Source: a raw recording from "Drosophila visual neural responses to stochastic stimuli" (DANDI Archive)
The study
The authors alter ion channel expression in single cell types of the fly motion-detection circuit and ask how the timing of excitatory and inhibitory inputs relates to speed tuning. T4 (light edges) and T5 (dark edges) are direction-selective cells; the amacrine cell CT1 is one of T4's inhibitory inputs.

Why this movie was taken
It is one of many recordings across genotypes. By its label (T4T5_GC6f_CT1) it is a genetic control: CT1 driver, no manipulation. A living female's optic lobe is imaged by two-photon microscopy (930 nm); GCaMP6f in T4 and T5 brightens as calcium rises. Left: fluorescence, fixed contrast. Right: dF/F against each pixel's 25th percentile in this clip, -59.1% (black) to +355.5% (white), dim pixels damped. The clip covers 0 to 59.69 s, the first 780 of 12762 raw frames, 4 averaged per frame (195 frames, about 0.31 s each), at the stated 13 Hz; the series header says 3 Hz, taken to be an error. Both panels have 1 px smoothing. Frames appear already motion-corrected, so black margins and jumps can occur; 9 raw frames were moved back. Visual stimuli were used, but what was shown here, and when, is not stored. Horizontal stripes or uniform flicker are probably stray stimulus light. Scale and orientation unknown; no structures are labelled.

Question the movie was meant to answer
How does calcium in T4 and T5 neurons vary over time and place during the session in an unmanipulated control?

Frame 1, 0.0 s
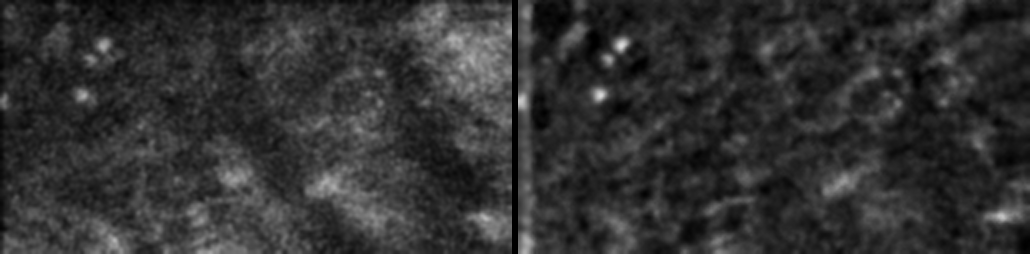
T4 and T5 are the first strongly direction-selective cells in the fly's motion pathway. From other work, T4 dendrites gather input in the medulla's innermost layer and T5 dendrites in the first lobula layer, and both send axons to four lobula plate layers, one per cardinal direction. Each cell compares excitation and inhibition from neighbouring points in visual space, so the relative timing of those inputs shapes its direction and speed preference. CT1, a single wide-field GABAergic cell whose terminals act nearly independently in each column, supplies part of the inhibition. Here CT1 is unmanipulated, so the recording shows how the intact circuit behaves.

Most T4/T5 processes now sit near their resting calcium: GCaMP6f gives dim, oblique bands typical of dense neurites, and dF/F is low across most of them. A few compact spots and some short, elongated patches stand above their own baselines, probably single terminals or neurite bundles with raised calcium, although tissue shift could also contribute. The ring in the close-up could be cytoplasm around an indicator-free nucleus, or neurites cut around an unlabelled profile; one frame cannot decide. Nor can it identify the layer, separate T4 from T5, or tell spontaneous from visually driven activity.

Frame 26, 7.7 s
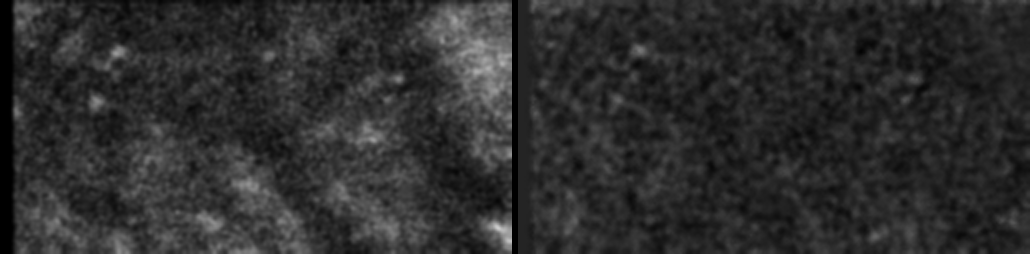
T4 and T5 stay close to resting calcium over these 8 seconds, with no rise shared across the neurite bands. The densest patch of processes remains bright in raw fluorescence while its dF/F stays low, so it probably holds more neurites or indicator and isn't more active. Quiet like this fits cells known from other work to respond weakly without motion in their preferred direction, but the stimulus is unknown, so CT1's inhibition can't be credited.

The ring and most of the elongated patches have lost their dF/F contrast by 1.2 s, all together and as the tissue shifts. GCaMP6f could decay that fast, but the joint loss across unrelated structures points to displacement or a focus change, so the first note's suggestion of raised calcium in those patches is weakened. The small cluster of spots persists, fading unevenly to weak dF/F. These are probably terminals or neurite cross-sections; falling calcium and movement through the focal plane both remain possible.

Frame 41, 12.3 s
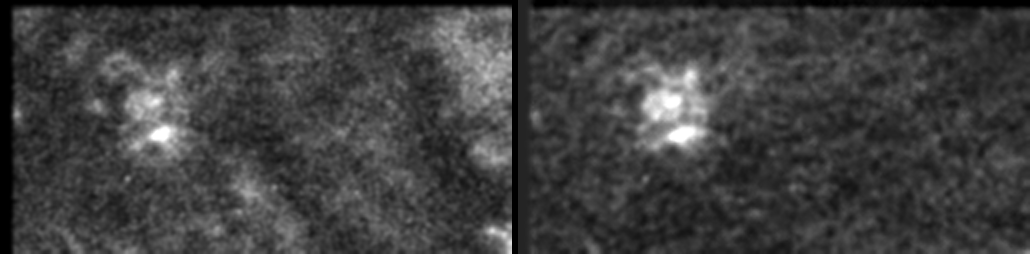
T4/T5 processes become active twice in this interval, and the second response travels. From 8.0 s several groups along the field margin opposite the small cluster of spots and the dense patch brighten in raw fluorescence and dF/F, first on the spots' side, then across toward the dense patch's side, and fade by about 10.2 s. Tissue shifts of a few micro-steps add the oblique streaks, but the groups stay raised after realignment, so calcium entry is the better reading.

From 11.4 s neurites at the spot-side margin brighten. By 12.0 s the rise has moved inward, and at 12.3 s a rounded profile and an elongated one beside it brighten about threefold still further in, while the dense patch stays put and barely changes. This steady advance suits calcium entering one set of retinotopic columns after another as an edge crosses visual space, though adjacent parts of the same neurons may contribute.

The whole field also brightens from 8.0 s by similar amounts in dim and bright structures, which suggests stray screen light more than calcium. If the screen is filling with light, T4 is the likelier responder. Other control flies are active at similar clip times, which favours a visual cause over spontaneous activity.

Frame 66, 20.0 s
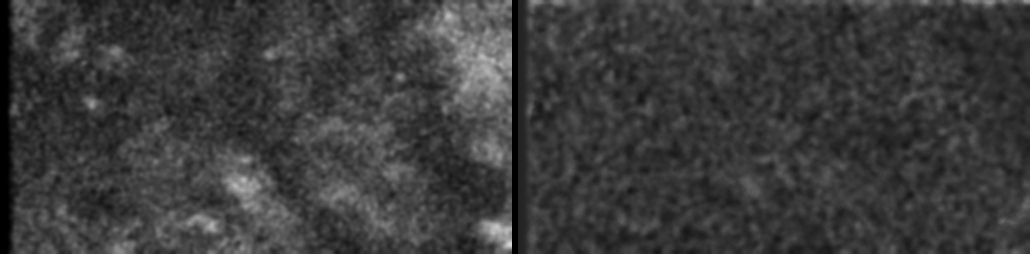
The active site keeps moving through the T4/T5 processes, then the population returns to rest. At 12.6 s neurites beyond the first group reach their peak as that group falls. At 12.9–13.2 s the rise lies further still toward the margin opposite the spots, with weak signal in the central band until about 13.8 s. The advance crosses about a third of the field per second. Each place stays above half its peak for only about 0.6 s, so calcium entry is brief and is followed by rapid clearance, as far as GCaMP6f can follow it. The dense patch keeps its place and outline after a shift of a few micro-steps, so a change of imaged plane doesn't explain the handover.

This strengthens the reading that successive columns respond to a moving stimulus, although its direction in visual space is unknown.

From about 14 to 20.0 s no compact group rises strongly. The general dF/F level stays above that of the first seconds, but the increase is nearly equal in dim and bright structures, so it probably comes from a steadily lit screen, not from calcium. T4/T5 need moving or changing contrast, so quiet under steady light would be expected; CT1's contribution can't be judged.

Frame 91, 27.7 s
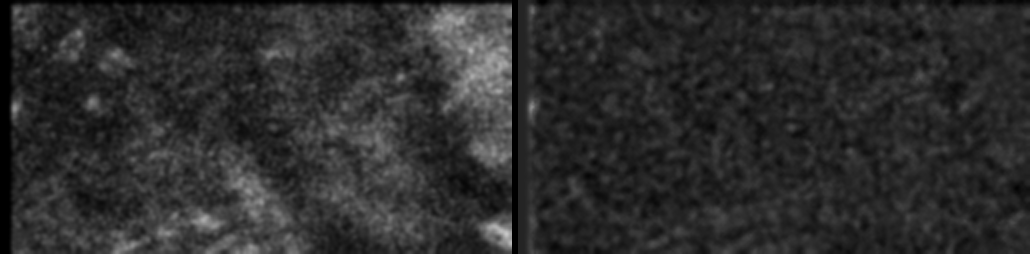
A second travelling response crosses the T4/T5 processes, in the same direction along the field as the one at 11.4–13.2 s. At 24.0 s a compact spot, its fan of neurites and a weaker group near the cluster of spots brighten at the spot-side margin. Two strong groups lie further in at 24.3 s, neurites beyond them take over at 24.6 s and a diffuse rise reaches the middle and beyond at 24.9 s; little is left by 25.2 s. The dense patch keeps its outline, so successive calcium entry along the retinotopic array is the best reading. The active strip is broader than before and only partly overlaps it.

The even background light has been falling since about 21 s. If the screen is darkening, this sweep could be T5 cells answering a dark edge, but the cell type can't be read from the images.

From 25.5 to 27.1 s a slender process at the opposite margin brightens, joined by weak central neurites, and both drop by 27.4–27.7 s. The process dims sharply with the tissue held in the same position, so a calcium rise is likely, although it lies at the edge. The streaks at 22.2–22.5 s coincide with a small displacement.

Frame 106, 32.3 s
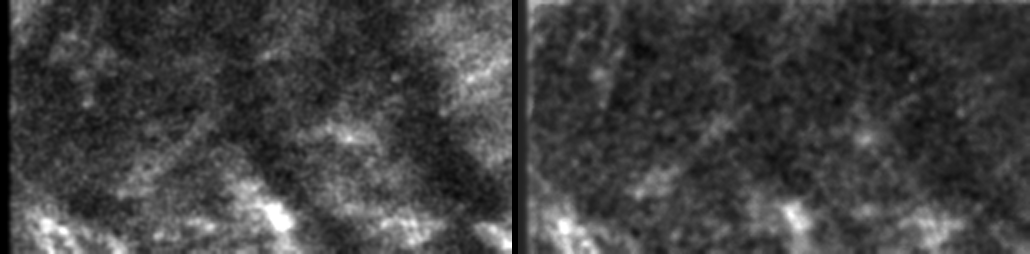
Several groups of T4/T5 processes become active within about 0.6 s after some four seconds near rest. Neurites in the corner of the opposite margin, on the spots' side, start at 31.7–32.0 s. By 32.3 s the central band, a patch across the dark gap and a profile further in have joined, with a fainter slender process. The order runs along that margin from the spots' side toward the dense patch's side, as it did from 8.3 s, and largely the same places respond. That repeat, about 24 s later, and activity in other control flies at similar clip times make a recurring visual stimulus more likely than spontaneous activity.

The even background light steps up again at 32.0 s, as it did at 8.0 s. If this is the screen brightening, T4 cells responding to a light edge could explain the activity; near-simultaneous rises at separate places would suit an edge long enough to cover many columns.

The dense patch keeps its outline and low dF/F, so the rises aren't a change of imaged plane, although small displacements may sharpen the slender process and the streaks at 28.3 s.

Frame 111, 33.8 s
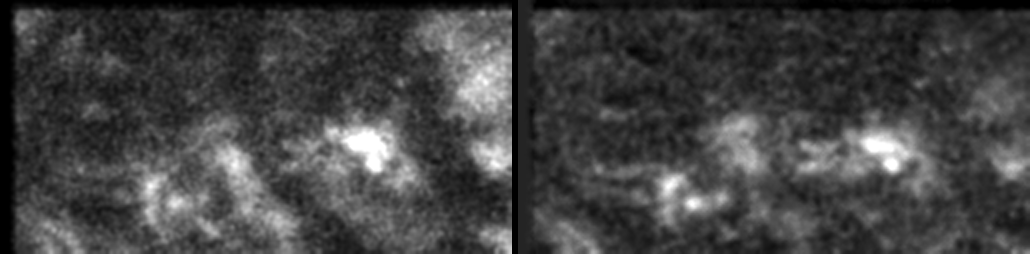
The T4/T5 groups at the opposite margin hold raised calcium for over a second, then activity moves inward. The central band stays above half its peak from 32.3 to 33.5 s, and the patch across the dark gap stays raised until 33.2 s; the corner group fades more gradually. Such holding suits repeated or prolonged input.

From 33.5 s the pattern changes. A compact profile further in, already moderately raised, brightens with a second spot beside it. By 33.8 s both are intense, a ring-like group has risen and the central band has lost most of its signal. Together they form a row across the field, deeper than the groups of 32.3 s.

The tissue is offset by only a few micro-steps and the dense patch and the structures near it keep their outlines, so a different focal plane is a poor explanation. Calcium entry into the next set of neurites is more likely, and the advance is away from the opposite margin, the reverse of the sweeps at 12 and 24 s. If those were edges crossing visual space, this could be one moving the other way. Small parts of the dense patch also rise weakly from 33.2 s.

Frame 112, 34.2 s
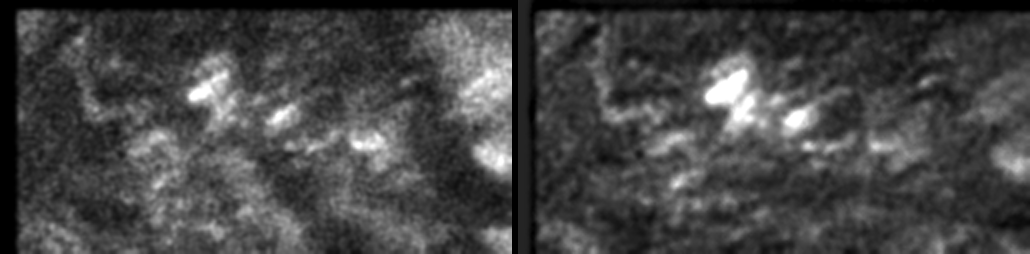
The active row of T4/T5 neurites advances again within one frame, toward the spot-side margin. Two oblique, elongated profiles that were weak or absent at 33.8 s now reach the top of the dF/F range, while the compact profile that had been intense dims sharply and the ring-like group loses its form. Signal has largely left the central band, so the rise is travelling in the same direction as at 33.5–33.8 s.

The dense patch, the bright spot beside it and the resting outlines nearby all keep their shapes once a small offset is removed. The switch is therefore better explained by calcium rising in the next neurites and falling in the last than by a new focal plane. Some smearing from the offset remains and may sharpen the slender, bent process near the cluster of spots.

A moving edge that reaches neighbouring columns in turn would give this order. GCaMP6f can rise within a frame, but each frame averages 0.3 s, so the finer sequence of single neurites can't be resolved.

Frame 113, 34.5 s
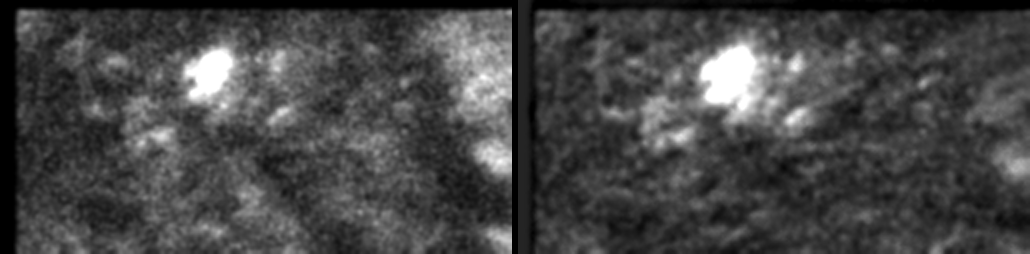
One group of T4/T5 processes now carries the strongest signal of the movie so far, as the travelling response moves closer to the spot-side margin. The larger oblique profile from 34.2 s becomes a broad, rounded body with raw fluorescence above the dense patch, while the second profile and the chain of neurites toward the dense patch fade. The body stays above half its peak from 34.2 s and its dF/F is still growing, so strong calcium entry is the best reading. Its breadth probably reflects adjoining terminals or dendrites active together, exaggerated by display saturation; a cell body cannot be ruled out.

Behind it, the rows that were active at 33.8 s have fallen nearly to baseline, and the central band and dense patch show their resting outlines. The imaged plane is therefore essentially unchanged, which supports the previous note: neurites fall silent behind the advance and switch on ahead of it.

The response is broader and stronger than in the sweeps at 12 and 24 s. A stimulus direction preferred by more of the cells in this plane could explain that, but neither their subtype nor the direction is known.

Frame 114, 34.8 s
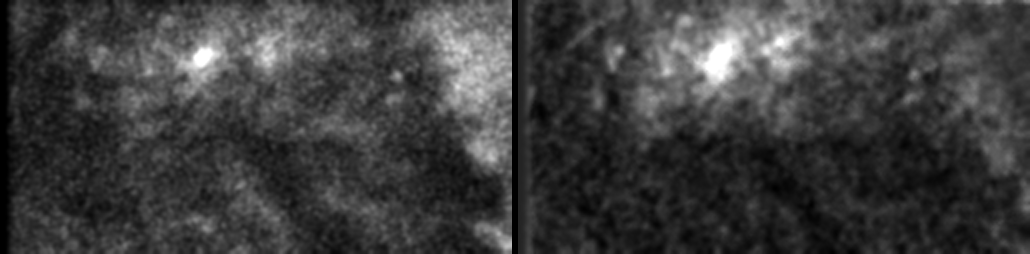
The travelling T4/T5 response keeps moving toward the spot-side margin. The strongest group contracts to a compact core while a neighbouring group nearer that margin and across the field brightens. The structures at the former site lose signal at a pace GCaMP6f can partly follow, and the dense patch keeps its outline, so falling calcium behind the advance explains most of the change.

The opposite half of the field and one side margin look darker only because one of the four averaged images lacks those parts: the border is straight and the loss is about a fifth of the signal. Calcium has not dropped below rest there, and the tissue has not tilted. Within the fully sampled part, dF/F is diffusely raised around the core. Weak calcium entry in many neurites or light from neighbouring planes could cause this halo, and the straight border exaggerates its contrast with the dim half.

The field's resting outlines can still be recognised beneath the dimming, so the movement of activity between neurites is not an effect of a different plane.

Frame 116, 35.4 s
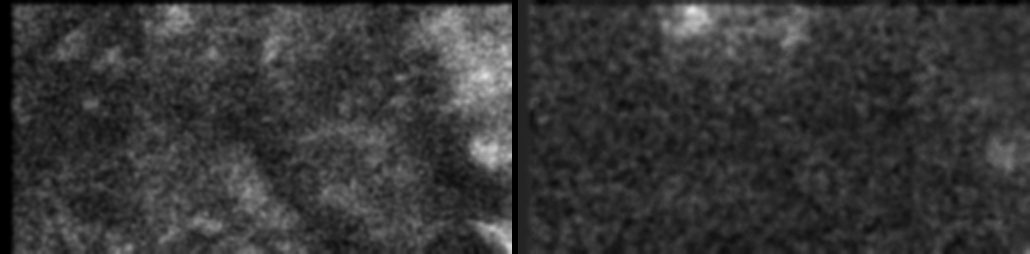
The travelling response reaches the spot-side margin and ends, leaving most T4/T5 processes near resting calcium. At 35.1 s the core is replaced by a ring with one intense corner, closer to the margin, with a second group beside it; by 35.4 s both have faded to moderate dF/F. Neurites at this margin peak at 35.1 s, after those at the former core, so the row of activity has crossed almost the whole field since 33.5 s, at about a third to a half of its depth per second.

The dimmed half recovers by 35.1 s simply because no image is missing there, and its oblique bands look as they did at rest. The ring could be cytoplasm around an indicator-free nucleus, or neurites around an unlabelled profile. It lies at the field's edge, so activity may continue beyond view.

The brief rise at each place, roughly 0.6 to 0.9 s, and the ordered crossing suit an edge passing over neighbouring columns, followed by calcium clearance. The rounded spot beside the dense patch is still raised, longer than the row itself, so some neurites respond more slowly.

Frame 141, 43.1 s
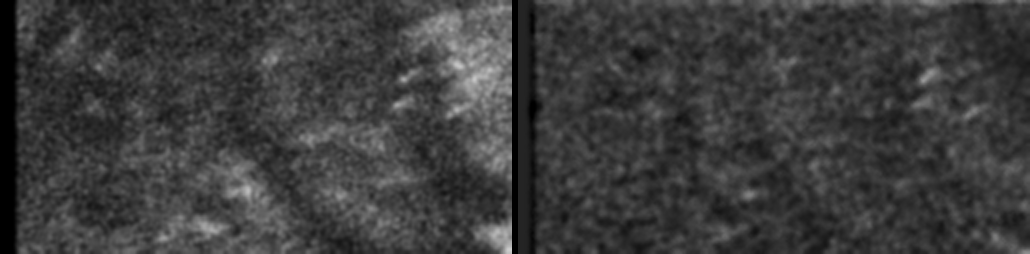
The T4/T5 processes settle back near resting calcium and stay there, with no strong rise seen through 43.1 s. Both groups at the spot-side margin have lost their signal in raw fluorescence and dF/F by about 36 s, while that margin is still in view, so falling calcium explains their end. The rounded spot beside the dense patch loses its dF/F more slowly and then its distinct outline, which suggests slow drift as well as calcium decline.

The overall dF/F level creeps up until about 38 s and then holds, as it did at 14–20 s. Dim and bright structures gain nearly the same amount, so stray light from a steadily bright screen is more likely than rising calcium. T4/T5 respond to moving or changing contrast, so little activity under steady light would be expected.

Only the small elongated profiles bordering the dense patch gain contrast, weakly and intermittently, and most clearly at 43.1 s. They could be terminals with slight calcium rises, but similar oblique streaks sharpen in the central band as the tissue shifts, so movement is more likely. The quiet doesn't show that CT1 is suppressing the cells.

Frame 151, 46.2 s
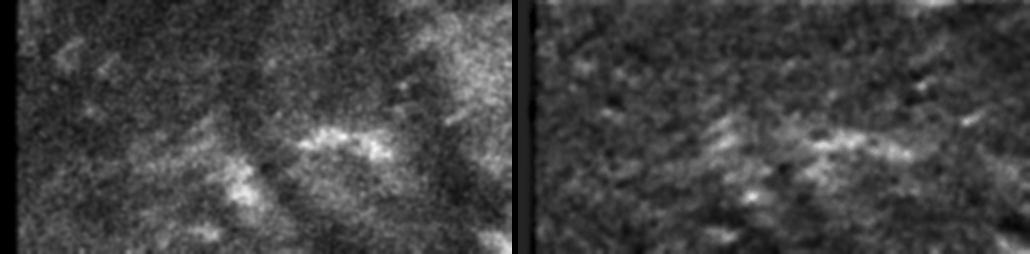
T4/T5 processes in the middle of the field become active in sequence after about two seconds near rest. From 43.7 to 45.5 s almost nothing rises above baseline, and the profiles bordering the dense patch gain little. At 45.8 s a compact group in the central band brightens in raw fluorescence and dF/F. At 46.2 s an arched row across the dark gap and neurites beside it are raised together, in a broad row closer to the spot-side margin than the first group.

The dense patch stays low in dF/F and keeps its outline, so calcium entry into successive neurites is likely. The two frames again place activity nearer the spot-side margin with time, the direction of the sweep at 33.5–35.4 s. Neighbouring columns reached in turn by motion could produce this.

Movement contributes fine oblique streaks, including beside the dense patch, as the tissue is offset by a few micro-steps at 46.2 s. The weaker neurites are therefore less certain. Background light is still steady, so it gives no hint whether a light or dark edge is involved, and T4 and T5 can't be separated.

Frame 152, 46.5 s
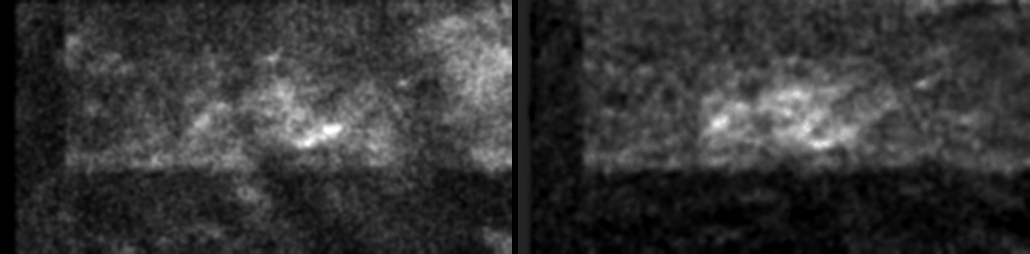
The travelling T4/T5 response continues, with the active row now nearer the spot-side margin than at 46.2 s. The neurites across the dark gap, one end of the arched row and others further in are raised in raw fluorescence and dF/F, and the band is both broader and stronger. The compact group of 45.8 s can't be followed, because it lies where data are missing.

The opposite part of the field and one side margin are dim with straight borders, and at about half strength, because roughly half of the averaged images lack those parts. The dense patch remains at its usual place with its outline intact, so the brain itself has not been carried far. A false alignment step in the stored frames, since undone, would explain the lost margins; the dimness says nothing about calcium there.

Within the fully sampled area, realigned images can still blur single neurites, so the mottled texture is less reliable than the position of the band. Its steady advance favours successive columns responding to motion over a new plane or random activity.

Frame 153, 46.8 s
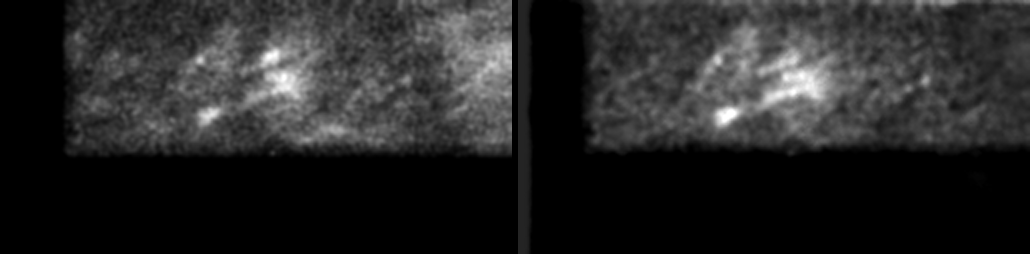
The active T4/T5 neurites lie still closer to the spot-side margin and resolve into distinct processes with raised calcium. A compact profile, only modestly bright before, intensifies, and beside it an elongated process widens into a branched or clustered end, with a thinner oblique neurite alongside. The short, intense curve of 46.5 s has faded, as neurites behind the advance would when calcium clears.

The opposite part of the field and one side margin are uniformly black, because all four averaged images lack them; activity there can't be assessed. The dense patch keeps its position and outline, so the bright processes are in the usual plane and their dF/F is measured against the right structures, apart from a slight offset and display limits. They are brighter than most of the dense patch, which stays low in dF/F.

Calcium entry into a local set of terminals or dendrites is therefore well supported. The ordered movement since 45.8 s, about a third of the field's depth per second, is the same as in the earlier sweeps and suits an edge moving across retinotopic columns.

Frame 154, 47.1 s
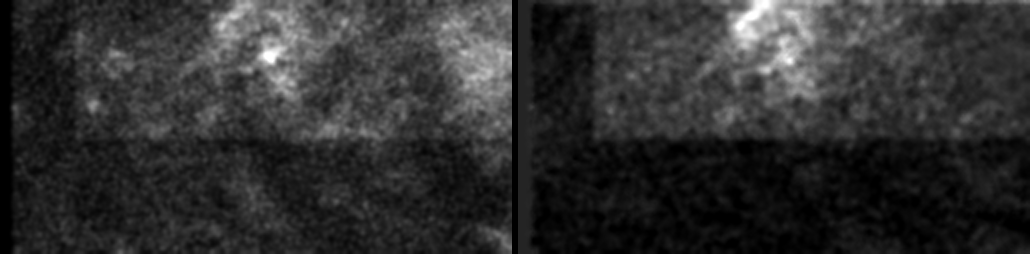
The travelling T4/T5 response has reached the spot-side margin. Neurites there are at the top of the dF/F range, while a bright spot and mottled neurites behind them are still raised and the processes that were intense at 46.8 s have lost their distinct shapes. The peak has moved in the same direction as in the three previous frames, so rising calcium at the margin and falling calcium behind it are the simplest reading.

The opposite part of the field and one side margin are again half dim with straight seams, because about half of the averaged images lack them. The dense patch and the cluster of spots are near their usual places and their outlines hold. Brighter structures from elsewhere have not been laid over the margin, and the low dF/F in the dim part doesn't mean calcium has fallen below rest.

Its size at the margin is less certain, since those pixels border the field and saturate the display. Each frame averages 0.3 s, so only the order of groups, not of single neurites, can be trusted.

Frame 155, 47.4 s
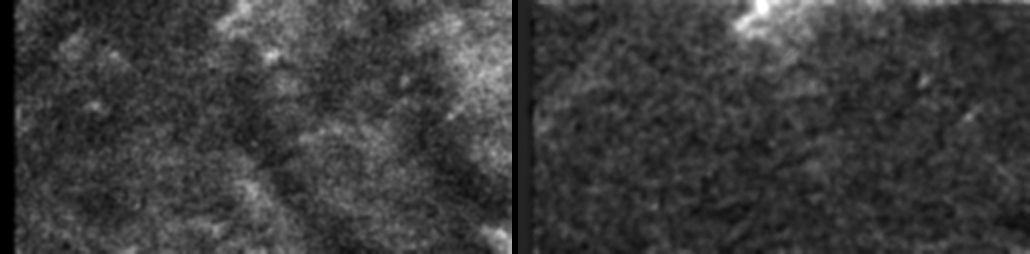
The travelling response ends at the spot-side margin, and most other T4/T5 processes are at or near resting calcium. The straight seams are gone, and the oblique bands look as they did before the response. The opposite part of the field can be judged again: it is dim in dF/F, so the rise in the compact group there at 45.8 s has ended, at a moment hidden by the missing data.

The central neurites have lost nearly all their dF/F, although a small spot remains visible in raw fluorescence. Where sampling was complete, each place stayed above half its peak for about 0.6 s, which suits brief calcium entry followed by clearance as the edge moves on.

The marginal group stays bright but is weaker than at 47.1 s. Its size remains uncertain because these pixels border the field. As in the sweep of 33.5–35.4 s, activity has crossed toward the spot-side margin, the reverse of the sweeps at 12 and 24 s. Both directions are thus represented in one plane, which would suit different T4/T5 subtypes, though subtype identity can't be shown here.

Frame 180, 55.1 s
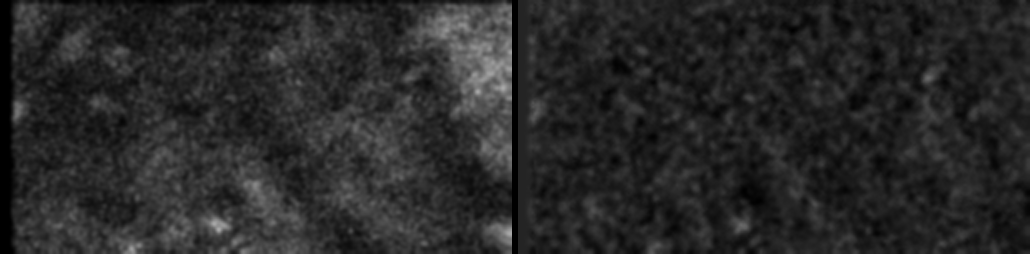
The T4/T5 population returns to near resting calcium, with two small exceptions. The group at the spot-side margin falls to a weak rise by 48.0 s, rises modestly again to about 49.5 s, and is indistinguishable from its surroundings by 52.6 s. The bright spot beside it barely shifts, so falling calcium, with a small second input, is more likely than drift out of view.

From 50.2 to 51.1 s a slender process at the opposite margin stands out in raw fluorescence, as it did at 26.5–27.1 s, then dims by 51.4 s with the tissue in nearly the same place. Calcium entry is therefore more likely than displacement, although it lies at the edge; oblique streaks elsewhere at 51.1 s come from a small offset.

The even background light falls from 47.7 s to its lowest level by about 52 s, in dim and bright structures alike, as expected if the screen darkens. T5 could be responding to that darkening, but T4 and T5 can't be told apart. From 52.6 to 55.1 s almost nothing rises; an opposite-margin spot gains too little to call a response. CT1's part remains untestable here.

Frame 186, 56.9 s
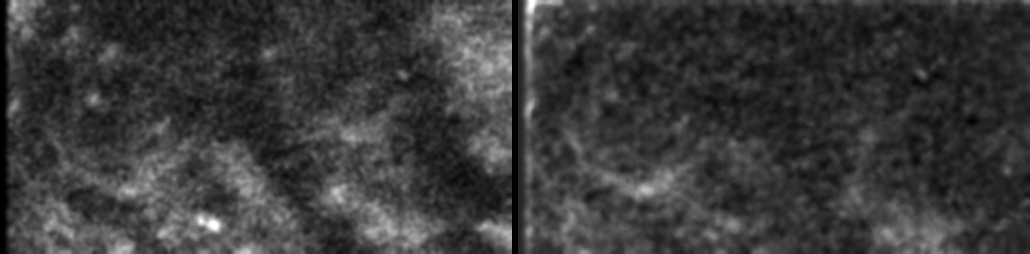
Groups of T4/T5 processes become active one after another along the opposite margin as the quiet ends. At 56.0 s a compact patch between the small cluster of spots and that margin brightens in raw fluorescence and dF/F. By 56.3 s the signal extends along a thin, curved process and the corner on the spots' side is raised. The patch is strongest at 56.6 s and partly fades by 56.9 s, as a group across the dark gap rises. The active area thus shifts along the margin from the spots' side toward the dense patch's side.

The same order, in largely the same places, appeared from 8.3 and 32.0 s, about 24 s apart. Such repetition points to a recurring stimulus rather than spontaneous activity, and suits a contrast edge reaching successive columns. The even background light also steps up from 56.0 s, as in those two episodes, so a brightening screen and T4 are plausible.

Tissue movement adds little: the dense patch keeps its outline and low dF/F. The side margin brightens partly as tissue enters normally blank pixels, so the faintest parts of the curved process are less certain than the patch.

